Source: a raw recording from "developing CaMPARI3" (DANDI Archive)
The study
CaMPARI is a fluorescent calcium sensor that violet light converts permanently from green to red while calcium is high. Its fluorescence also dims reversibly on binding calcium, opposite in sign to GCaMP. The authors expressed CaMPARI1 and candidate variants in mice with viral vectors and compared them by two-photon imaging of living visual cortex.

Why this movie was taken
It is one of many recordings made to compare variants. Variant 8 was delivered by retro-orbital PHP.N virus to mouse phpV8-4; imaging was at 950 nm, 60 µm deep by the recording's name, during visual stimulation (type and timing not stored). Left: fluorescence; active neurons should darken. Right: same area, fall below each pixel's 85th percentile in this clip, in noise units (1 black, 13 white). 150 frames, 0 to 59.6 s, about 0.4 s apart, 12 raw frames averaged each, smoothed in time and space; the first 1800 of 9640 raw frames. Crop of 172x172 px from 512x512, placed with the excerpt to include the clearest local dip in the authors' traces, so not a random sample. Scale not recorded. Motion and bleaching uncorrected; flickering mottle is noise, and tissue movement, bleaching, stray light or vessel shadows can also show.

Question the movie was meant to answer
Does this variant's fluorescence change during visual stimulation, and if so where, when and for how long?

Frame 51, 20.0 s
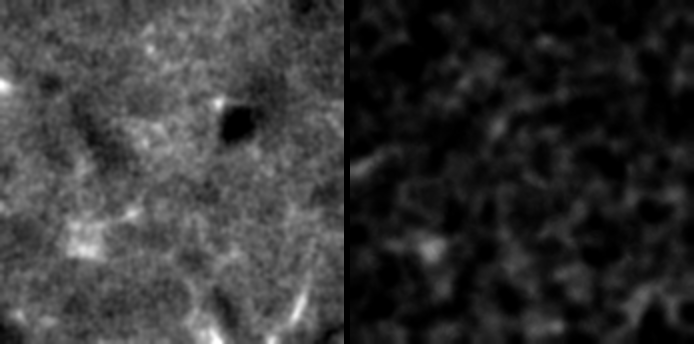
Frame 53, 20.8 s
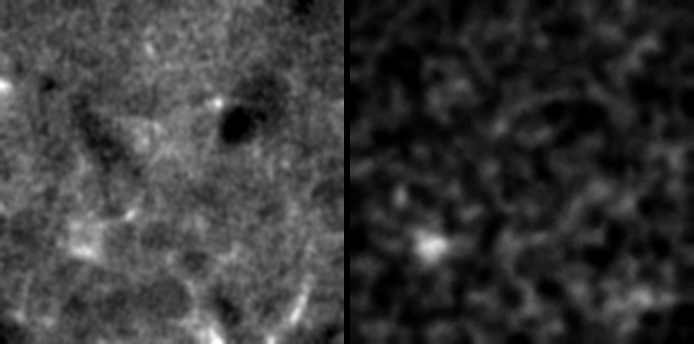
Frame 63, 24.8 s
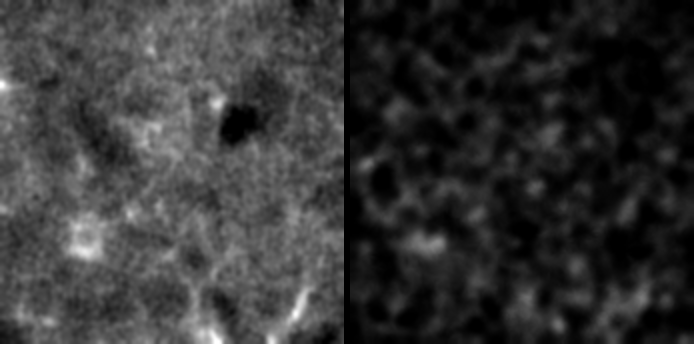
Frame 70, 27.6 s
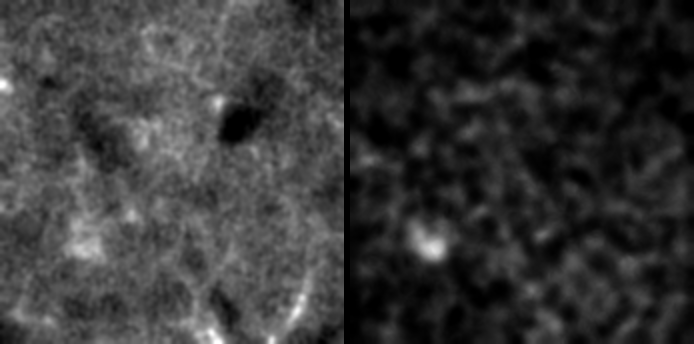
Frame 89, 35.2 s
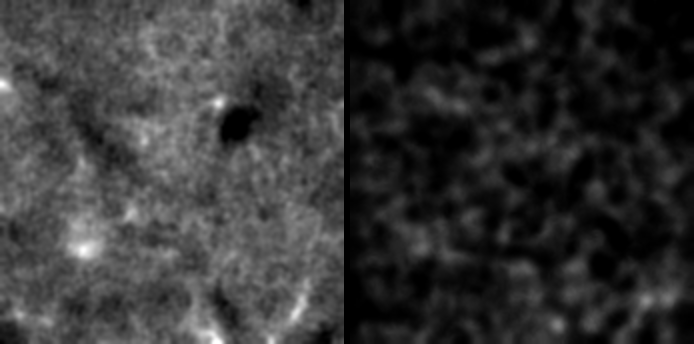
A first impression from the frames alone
One soma-like body dims and fully recovers repeatedly, with its main dips about 7-8 s apart. Seen: once the tissue has settled, the body's dip stands out at 20.8-22.0 and 27.2-28.8 s. Weaker dips follow near 36-37, 44-45.6 and 52.4 s, and a broader one at 54.4-56 s. Between them it blends into the background, and fine dendrites stay sharp during the two strong dips. Established: calcium binding dims CaMPARI reversibly. Inference: these are calcium loads in one cell, possibly paced by an 8 s stimulus cycle. Against locking: an extra dip near 41 s, and a 28.8 s event that starts about a second before the inferred onset. Spontaneous slow bursting is a real alternative. The crop was selected to contain a clear dip, so the presence of a dip is not itself surprising; the spacing is what matters.

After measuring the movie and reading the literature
One neuron dims twice; no rhythm shown
One bright nerve cell body in mouse visual cortex darkens and recovers twice within about ten seconds, as this calcium sensor should when a cell is active, but over the rest of the minute its weaker dips are close to noise and no regular rhythm can be shown.

The test that the claim most needs came out against it: when the search over periods from 4 to 12 s is counted, the cell's trace shows no significant rhythm (p = 0.53). The decisive test, all 9640 frames against a stimulus log, could not be run.

What is seen is narrower. CaMPARI dims when it binds calcium. One cell body drops from 116 to 82 units above its surround at 21.6 s, recovers to 111, drops to 90 at 27.6 s and returns to 112. These 2 of the 7 listed dips exceed the largest dip at all of about 389 control locations; 55.2 s passes the 95th percentile; the other 4 do not. The two strong troughs are 6.0 s apart.

Processing is unlikely to have made them. They are in the trace before motion correction, no cell pixels are clipped, and smoothing over 0.4 s cannot create dips lasting seconds. The excerpt was chosen to contain a dip, so finding one is expected, and smoothing does make noise look like slow waves, which is why the weaker dips should not be trusted.

A calcium rise is the natural cause, but it is inferred. Six other bright structures lose at most 11% of their contrast in these windows, against 25% and 17% for the cell. Yet they are small and noisy, with dips of 24-35% at other times, two of which fall near 21.6 and 27.2 s. Image correlation also falls slightly at 21.6 s and the cell's apparent centre moves by about a pixel. Some local axial movement is therefore not excluded. The bigger darkening at 14.4 s is mostly movement.

An 8 s stimulus cycle is probable: closely matching published methods use 4 s gratings and 4 s gray, eight directions and five repeats, or 320 s, near this file's 321 s. A cell in rec_15979786 darkens on that clock and the field in rec_15979985 brightens on it. Using one clock for all files assumes that stimulus and imaging start together. On it, this cell's agreement with the locked cell is r = 0.27 (p = 0.10 to 0.18), matched by 7% of control locations and best at a 1.2 s lead. One single-period test was favourable (p = 0.035), and the two cells' phases are about 1.2 s apart. About five cycles cannot separate a direction-selective response from spontaneous activity.

Repeated, recovering dimming of a localised cell was seen in 1 of 5 other movies. Reversible dimming of single V1 neurons is already published for CaMPARI1 and CaMPARI2, nearest in PMC9871923. What is left is one more cell, in variant 8, which I did not find in print.

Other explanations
1. Spontaneous activity unrelated to the stimulus (about 45%). For: no periodicity after counting the search (p = 0.53); the 27.6 s dip begins at about 26.4 s, 1.6 s before the inferred onset; correlation with the locked cell in 9786 is 0.27 (p = 0.10 AR2, 0.18 phase-randomised), 7% of control locations match as well, and it peaks at a 1.2 s lead. Against: a single test at 8.03 s gives p = 0.035, and trough phases of the two cells differ by only about 1.2 s of 8 (5.99 and 7.23 s).
2. Axial or local movement (about 15% for the two main dips; main cause at 14.4 s). For: the four points under 'Against' above. Against: 6 other bright structures lose at most 11% in the same windows against 25% and 17%; movement-template scores after 16.8 s are about 0.05 or less in size against 0.91 at the event.
3. Bleaching: slow and field-wide, 314 to 281 units; cannot recover.
4. Noise: accounts for 4 of the 7 dips, not for the two strong ones.
5. Monitor light: may explain the field brightening in 9985; wrong sign and spread for this cell.

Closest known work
PMC9871923 (opened, passages), the nearest: CaMPARI1 and CaMPARI2 in mouse V1, 950 nm, 30 fps, 512x512, gratings 4 s then 4 or 8 s gray, 5 repeats; reports fluorescence decreases during stimulation in some neurons (tuned fraction 0.125 and 0.033). Same: reversible dimming of single V1 cells, probably the same kind of stimulus. Differs: CaMPARI1/2 rather than variant 8 by PHP.N; lightly anaesthetised there, state unknown here. The text refers to Figure 4 for these recordings; not seen. Left as new: only one more cell, in variant 8.
PMC6202339 (opened, passages): CaMPARI2 responses of single V1 cells to eight grating directions; other variant and delivery.
PMC10570384 (opened, passages): CaMPARI2 snapshots; 4 s grating plus 4 s gray with jGCaMP7s; no variant 8 found in the passages read.

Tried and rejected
- Soma-restricted dimming (spot and linking process r = 0.02 each): dropped, because the spot's own fluctuations reach 33% of its contrast.
- Regression of motion components (R2 0.53): overfits; cc included the cell. Repeated without the cell (r = 0.25).
- Trough phases printed in a check have a sign error; recomputed in a check.
- Rayleigh test on 3 passing dips: R 0.44, p 0.56, uninformative.
- z values in a check use windows chosen on the cell and are biased; a check avoids this.
- Leaving out any one cycle keeps r between 0.24 and 0.42: does not rescue significance.
- First motion-correction script failed. Raw frames and stimulus log were not available.

